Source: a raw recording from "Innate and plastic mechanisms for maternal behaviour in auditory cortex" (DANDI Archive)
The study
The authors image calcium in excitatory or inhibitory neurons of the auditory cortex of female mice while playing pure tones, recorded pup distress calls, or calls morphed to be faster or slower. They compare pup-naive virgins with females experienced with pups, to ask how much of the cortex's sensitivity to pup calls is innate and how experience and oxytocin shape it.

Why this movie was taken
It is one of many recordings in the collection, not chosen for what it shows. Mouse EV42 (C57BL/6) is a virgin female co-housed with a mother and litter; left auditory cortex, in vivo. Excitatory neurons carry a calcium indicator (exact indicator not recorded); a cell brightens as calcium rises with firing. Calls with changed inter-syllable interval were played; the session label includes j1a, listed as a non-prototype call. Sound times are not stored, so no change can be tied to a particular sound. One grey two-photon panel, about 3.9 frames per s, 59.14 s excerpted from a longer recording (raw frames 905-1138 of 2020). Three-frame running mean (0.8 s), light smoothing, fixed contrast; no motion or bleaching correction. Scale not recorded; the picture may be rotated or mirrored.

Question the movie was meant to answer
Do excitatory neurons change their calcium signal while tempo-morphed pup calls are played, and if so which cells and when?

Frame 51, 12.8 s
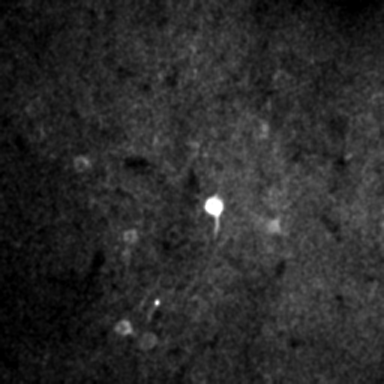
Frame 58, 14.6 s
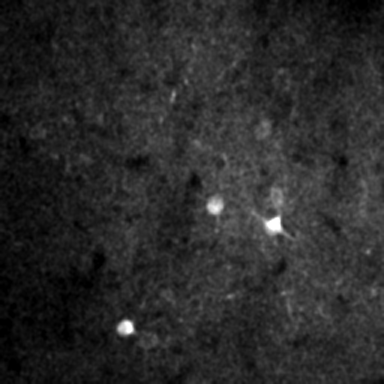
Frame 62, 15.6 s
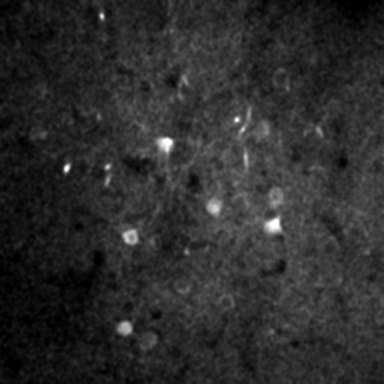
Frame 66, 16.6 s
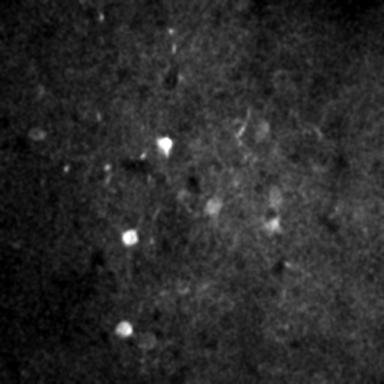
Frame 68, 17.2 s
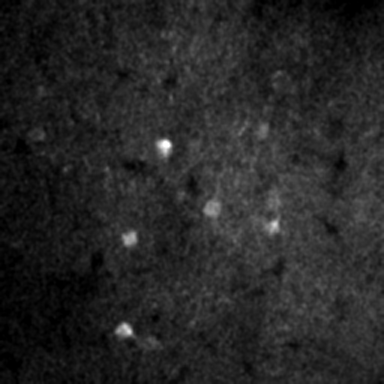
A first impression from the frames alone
Ring on the rise, filled soma on the decay: the nuclear signal may lag the cytoplasm. Seen: the left soma is a clear ring with a dark centre at 11.8, 15.6 and 56.1 s, then becomes solid at 16.6 and 57.3 s. While decaying at 20.0-21.8 s it looks filled at brightness no greater than that of the earlier rings. The cell left of the lower ring is a ring or crescent at 12.8 and 26.9 s, solid by 13.3 and 28.7 s, still filled while dim at 43.8 s, and ring-like again near 55.6-56.1 s. Display saturation hides the centre at the peaks but cannot explain a filled soma at moderate brightness. Known: nuclear calcium rises and falls more slowly than cytoplasmic calcium, and some indicator can enter nuclei. Inference: strong bursts load the nucleus, which could matter for activity-dependent transcription and would lengthen whole-soma traces.

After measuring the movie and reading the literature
Cell centres often light up after their rims
In movies of mouse hearing cortex, 23 of 28 measured nerve cells had a brighter centre, relative to the rim, while dimming than while brightening, as expected if the signal in the nucleus slightly trails the signal around it.

The decisive tests, a nuclear marker, a nuclear-excluded indicator and axial position, cannot be run on these movies. A testable part of the idea, slower nuclear decay, came out against it.

What is seen is solid. When the left neuron starts an event it is a rim around a dark centre; as it fades, the centre is filled. At a rim brightness near 1,100 units, centre/rim is 0.75 rising (f47) and 1.6-1.7 falling (f69-70); later 1.06 (f219) against 1.65 (f229). At one matched level per event it holds in 6 of 6 events there and 3 of 3 in the neuron left of the lower ring.

Beyond these two, 23 of 28 cells show it when the repeat movies of the same field are left out, and 60 of 83 events. A simulation without lag gives 50%. It is significant in two of four mice, EV42 (8 of 9 cells) and EV52 (9 of 9); only suggestive in the pup-naive mouse (4 of 6, p = 0.16); absent in EV86 (2 of 4). EV52 gives the clearest picture: a sharp ring at f37-39 and f164-166 becomes a solid disc.

Artefacts are unlikely. Saturated frames were dropped and gamma undone. The running mean and smoothing treat centre and rim alike and are symmetric in time, so they should blur a lag rather than create one; raw frames were not available to check. A focus shift would move all cells together, yet at f61 one cell is a ring (0.59) while another is filled (1.58). Twelve boutons and neurites show no systematic loop, though single ones vary widely.

The likely reading is that the centre is the nucleus and its signal follows the cytoplasm; about 75%. Identity and cause are untested, and fluorescence at the centre may include out-of-focus cytoplasm. The lag is small: median 0.05 s over 44 cell records, up to 0.26 s in the listed cells. Centre and rim fall at similar rates (1.94 and 2.02 s; 102 decays), so the loop reflects a late rise, and whole-soma traces are lengthened little. Loading by strong bursts is weak: 9 of 14 cells. Transcription is untested.

The nearest opened paper, PMC9795003, shows a delayed nuclear rise in cultured hippocampal neurons; PMC9699699 shows nucleus-filled neurons with slower events in vivo; PMC1950097 found no envelope delay. The source paper could not be opened. What remains new is only the setting: a similar, shorter lag within single cortical cells in vivo.

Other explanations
1. Display saturation or gamma (under 3%). For: peaks clip. Against: saturated frames excluded and gamma undone; a fixed nonlinearity gives no loop.
2. Averaging or excerpting (under 3%). The centred 3- or 5-frame mean and the 0.6-1.1 px smoothing are applied alike to centre and rim and are symmetric in time, so they blur the lag but should not give it a direction (inference); the no-lag simulation gives 50%, though it did not remodel the smoothing. The single plane is not a projection, and the excerpt is continuous. Unsmoothed raw frames were not available.
3. Motion or focus (about 7%). For: axial position unmeasured; in-plane drift reaches 2.2 px. Against: opposite states in one frame, no link to shift, fixed-ROI result. Slow axial drift may still explain L's darker centre before f62.
4. Out-of-focus cytoplasm in the centre, or fine dendrites beside the rim brightening first (about 12%). For: no nuclear marker; apparent soma area falls from about 200 px rising to 160-170 px decaying. Against: a sharp, round, nucleus-shaped dark centre; boutons and dendrite show no systematic loop, but with smaller radii.
5. Same calcium time course but different indicator kinetics in the nucleus: not excluded and included in the 75%, since only fluorescence is claimed.

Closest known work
Nearest: PMC9795003 (opened), cultured hippocampal neurons, Fura-2: delayed, smaller nuclear rise, flux peak about 0.6 s after onset against 0.2 s in cytoplasm. Same: nucleus after cytoplasm within one soma. Differs: in vitro, imposed stimulation, calibrated dye, marked regions. Left as new: only the appearance of a similar, shorter lag in vivo in auditory cortex, without a nuclear marker.

PMC9699699 (opened), mouse S1 in vivo, GCaMP6m: nucleus-filled neurons have wider events and slower on/off rates. Same: nuclear indicator in vivo. Differs: the passages read treat filling as a property of the cell, not a state changing within an event.

PMC4244806 (opened): nuclear GCaMP3 about twice as slow as non-nuclear; separate constructs.

PMC1950097 (opened): a counter-result; uncaging shows no measurable delay at the nuclear envelope, at 2.5-11.6 Hz.

PMC4405540 (not opened; abstract): nuclear calcium in cardiomyocytes.

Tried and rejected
- Slower centre decay: rejected (53 of 102 decays, p = 0.20; selected segments agree).
- Low-pass fit of rim to centre: best tau 0 in about half of cells including L, mostly 0.25 s elsewhere, 0.5-0.75 s in two EV52 cells; no lag gained in L by this method. One EV86 cell fitted better in reverse and another had a matched difference of -0.47.
- Derivative-sign binning: same direction, smaller (+0.14 L, +0.31 B).
- Always-ring cells as negative controls: mixed, TOP loops too (+0.30).
- Matching on centre level: loop in 40 of 46 cell records.
- Controls are not all flat: single boutons range from -0.36 to +0.31, so one cell alone proves little.
- Burst loading in controls: only 2 had enough events (1 of 2 positive), so untested there.
- Pup-experience effect: not testable with one naive mouse.
- Searches for a within-cell loop in cortex in vivo returned none.

